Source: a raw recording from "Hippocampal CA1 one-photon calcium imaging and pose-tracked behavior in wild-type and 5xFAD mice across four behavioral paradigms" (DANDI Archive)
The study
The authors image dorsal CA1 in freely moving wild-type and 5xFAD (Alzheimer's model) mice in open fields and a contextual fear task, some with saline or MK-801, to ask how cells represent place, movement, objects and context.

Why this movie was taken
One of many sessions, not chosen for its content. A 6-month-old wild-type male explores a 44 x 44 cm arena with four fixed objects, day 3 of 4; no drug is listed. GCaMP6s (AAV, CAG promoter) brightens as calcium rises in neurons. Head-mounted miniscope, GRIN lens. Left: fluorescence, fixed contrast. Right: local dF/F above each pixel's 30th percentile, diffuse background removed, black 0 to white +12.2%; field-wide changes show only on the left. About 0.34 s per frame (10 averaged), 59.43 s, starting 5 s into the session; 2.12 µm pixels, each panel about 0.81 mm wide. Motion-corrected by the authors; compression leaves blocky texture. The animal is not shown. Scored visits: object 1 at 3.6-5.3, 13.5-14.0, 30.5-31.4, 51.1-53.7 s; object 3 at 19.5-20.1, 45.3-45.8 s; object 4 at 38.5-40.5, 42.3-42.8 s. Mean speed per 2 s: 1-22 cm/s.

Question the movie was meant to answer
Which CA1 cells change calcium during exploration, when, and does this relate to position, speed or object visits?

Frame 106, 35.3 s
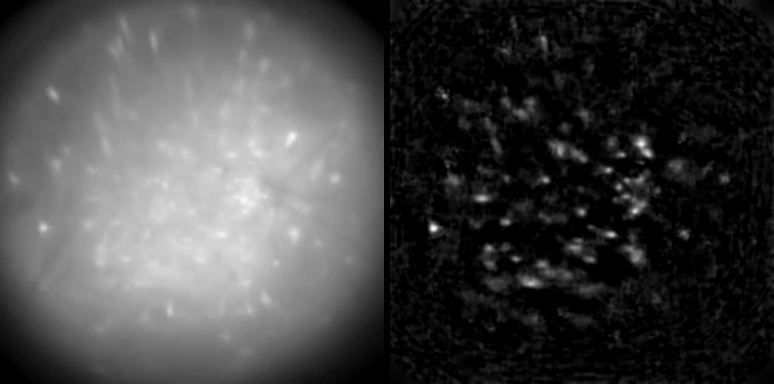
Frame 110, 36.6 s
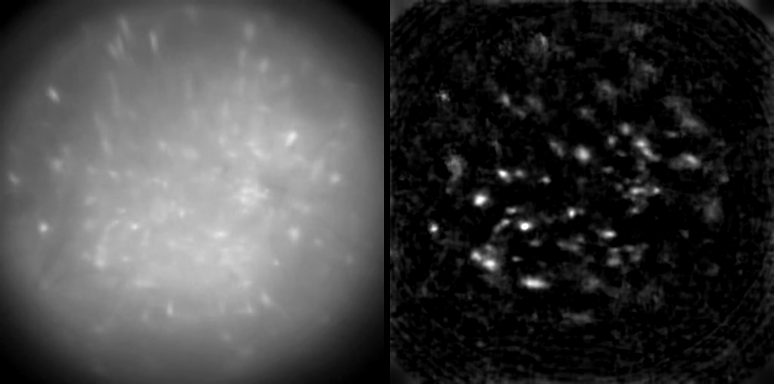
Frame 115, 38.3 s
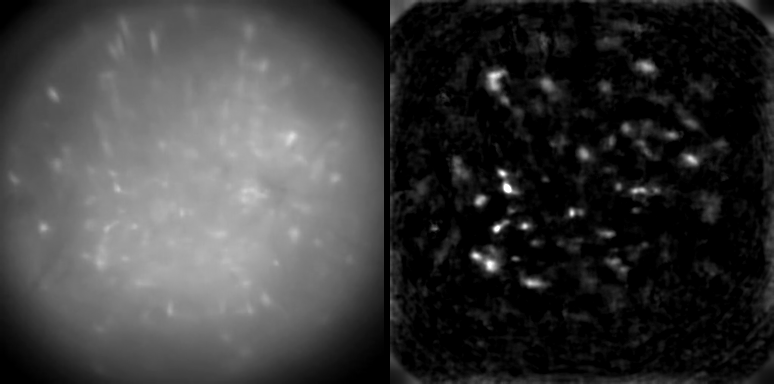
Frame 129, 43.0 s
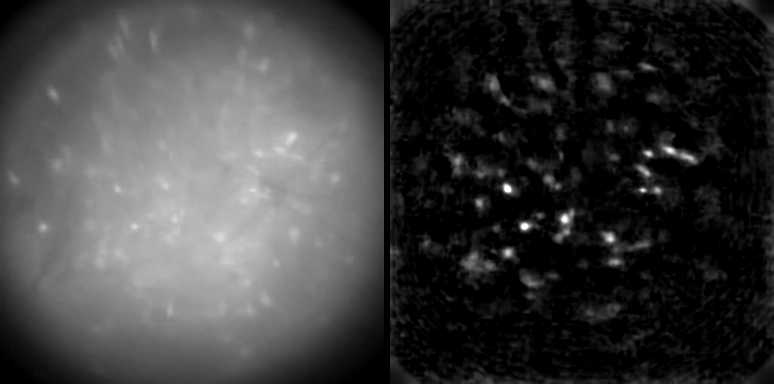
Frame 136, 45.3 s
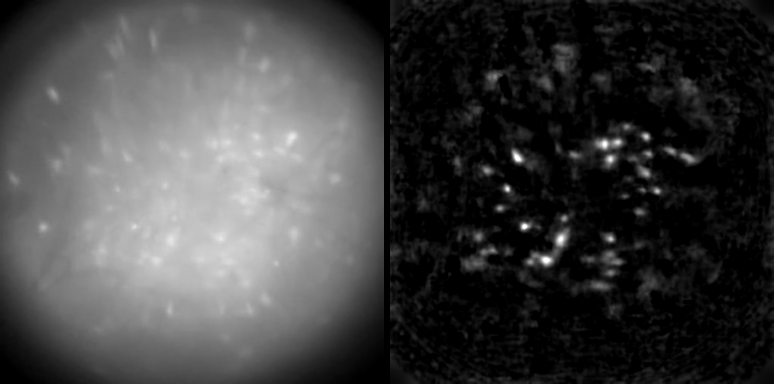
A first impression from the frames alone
Ensemble turnover slows when the mouse stops. Seen: the same left-of-centre cells recur across many sampled frames while the mouse moves at 1-2 cm/s. The compact cell strongest at 36.6 s is still recognisable at 38.9, 40.6, 43.0, 44.0 and 45.7 s, with dips and new surges. The cell that appears just before object 4 is visible from 38.3 to 45.7 s. At travelling speeds, most of the bright set is replaced between samples about 3 s apart (8.7 vs 11.4 s, 23.5 vs 26.9 s). The notes stress turnover during stillness, but the rate looks lower there. Inference: if turnover scales with path length rather than time, that supports location coding at the population level without needing a place-field map. The members that do change at rest would be the internally generated or attention-related part. Caution: the glow is lowest then, which makes cells easier to follow, and slow GCaMP6s decay adds apparent persistence.

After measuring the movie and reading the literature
Active brain-cell set changes slowly during pauses
In four of four clips from three mice with varied speed, the set of active hippocampal cells was replaced more slowly when the mouse slowed or paused, but two mice that stayed still for most or all of a minute did not show the same slow replacement, and whether location is the cause was not tested.

First, what could not be shown. Whether place causes the effect needs the animal's positions, which were not available; and the stronger claim, that turnover follows distance rather than time, is not generally borne out. Path length adds to elapsed time on event data in two movies, marginally in this one and not in a fourth; on raw traces clearly in only one.

What is seen is narrower. From about 36 to 44 s this mouse barely moves, by a wall and at object 4. Cells that were quiet switch on and stay in use; one surges three times. Sets of the 25 most active cells 3 s apart share about 0.62 of members, though two other stretches reach about 0.6, and the running pairs named by the first reader still share 12 of 25. The effect is not peculiar to the left group.

Slow calcium decay could fake persistence, so I counted only fresh rises above it. Event patterns 4 s apart are more alike at low speed in 4 of 4 movies with varied speed (3 mice), and in 8 of 8 slow runs against the non-slow median of the same movie. No shifted speed trace matched it. In this movie it remains when the bout is removed and when background glow is controlled. Averaging over 0.34 s cannot create a 4 s effect. Display baseline and contrast were avoided by using the left panel.

Contrary results: regressing glow out of raw traces reverses the effect here; a z-scored top-cell count shows no difference here; the image is darker and sharper at rest, which helps detection; decay is slightly longer at rest; the number of repeatedly firing cells in the bout is ordinary; the recurrence result rests on 10 events.

Two mice that stayed still for most or all of a minute do not show the slow-run level of similarity (0.129 and 0.147, against 0.180-0.346), and same-cell recurrence is near expectation in the mouse that never moved. So stillness alone is not enough. They are different animals, and prolonged rest may be another state.

The likeliest reading is that an animal pausing briefly stays inside the same place fields. Different slow epochs use different cells, which fits, but arousal or attention is not excluded. Nor can cells that change at rest be called internally generated from these data. The principle is known: the nearest opened paper, PMC13400744, shows CA1 location firing during immobility, as does PMC11888600. What is left is a measurement of turnover, modest and expected. A decisive test would compare the same spot at different speeds, and short with long stops, within one animal.

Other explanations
1. State, arousal or attention slows turnover independently of place: not separable here; epoch-specific patterns argue only against one fixed 'stillness' set, and other6 and other3 argue against stillness alone being sufficient. About 20%.
2. Calcium decay alone: medians 2.78 s slow vs 2.48 s fast in main and 3.08 vs 2.51 in other4, so decay runs slightly longer at rest and a single tau under-corrects it a little. Against: effect persists with tau 4.0 s. It explains the 44-52 s tails. About 8%.
3. Optical or background effect: glow follows speed (r 0.60) and the image is sharper when slow (sharpness r -0.40), both favouring easier detection at rest; background regression reverses the raw effect in main. Against: event effect survives background control in main, other4, other2, other5 (partial rho -0.46, -0.28, -0.24, -0.41 centred). In other2, background keeps its own effect (-0.31). About 10%.
4. Few independent bouts, chance: 8 slow runs in 3 mice; smooth speed traces give few independent shifts. About 7%.

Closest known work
Nearest: PMC13400744 (opened at passages). Head-fixed mice, electrophysiology: CA1 place cells fire more in than out of field during active and quiet immobility; a running-trained decoder works in active but not quiet immobility. Same: location-selected firing outlasts movement, and depends on the kind of immobility. Differs: no measure of ensemble turnover against time or distance in the passages read. Left as new: only that measurement, in freely moving one-photon data.
PMC11888600 (opened at passages): ThermoMaze; CA1 ripple spikes encode position, place-specific firing persists in waking immobility. Differs: ripple spikes, long rests, no turnover rate.
PMC8775446 (opened at passages): miniscope CA1 imaging with AAV-DJ-CAG indicators; population activity reconstructs a circular track. No treatment of rest in the passages read.
PMC8565928 (not opened, abstract): theta sweeps and behaviour-dependent maps; background only.

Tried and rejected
Raw PV correlation: confounded by decay and glow. First deconvolution accepted about 490 events/s, too permissive; replaced by thresholded decay-corrected rises. Background regression of raw traces: reverses the effect in main, but glow and bout coincide, so I replaced it with a partial correlation on events. Top-K by z-score: no difference in main or other4, higher at rest in other2 (0.13 vs 0.07); kept as contrary evidence. Mean-centred similarity alone: biased in stationary clips, so the uncentred version was added. Higher event threshold (7) gives too few slow events: 4 vs 0.9 expected in main, 1 vs 0.6 in other4.
Corrections to the first version: I had written that sharpness opposes the optical rival; it is higher at rest and favours it. I had also claimed that raw persistence is not carried by static blemishes; that was not tested and is withdrawn.
Processing: each frame averages 10 raw frames (0.34 s), too short to create 4 s persistence. The per-pixel 30th-percentile baseline and local background subtraction could shape the right panel, so tests used the left panel with my own local filter. Compression and out-of-focus light remain. The clip is 1 of 10 minutes, one slow run. Shifts at most 0.3 px in main.

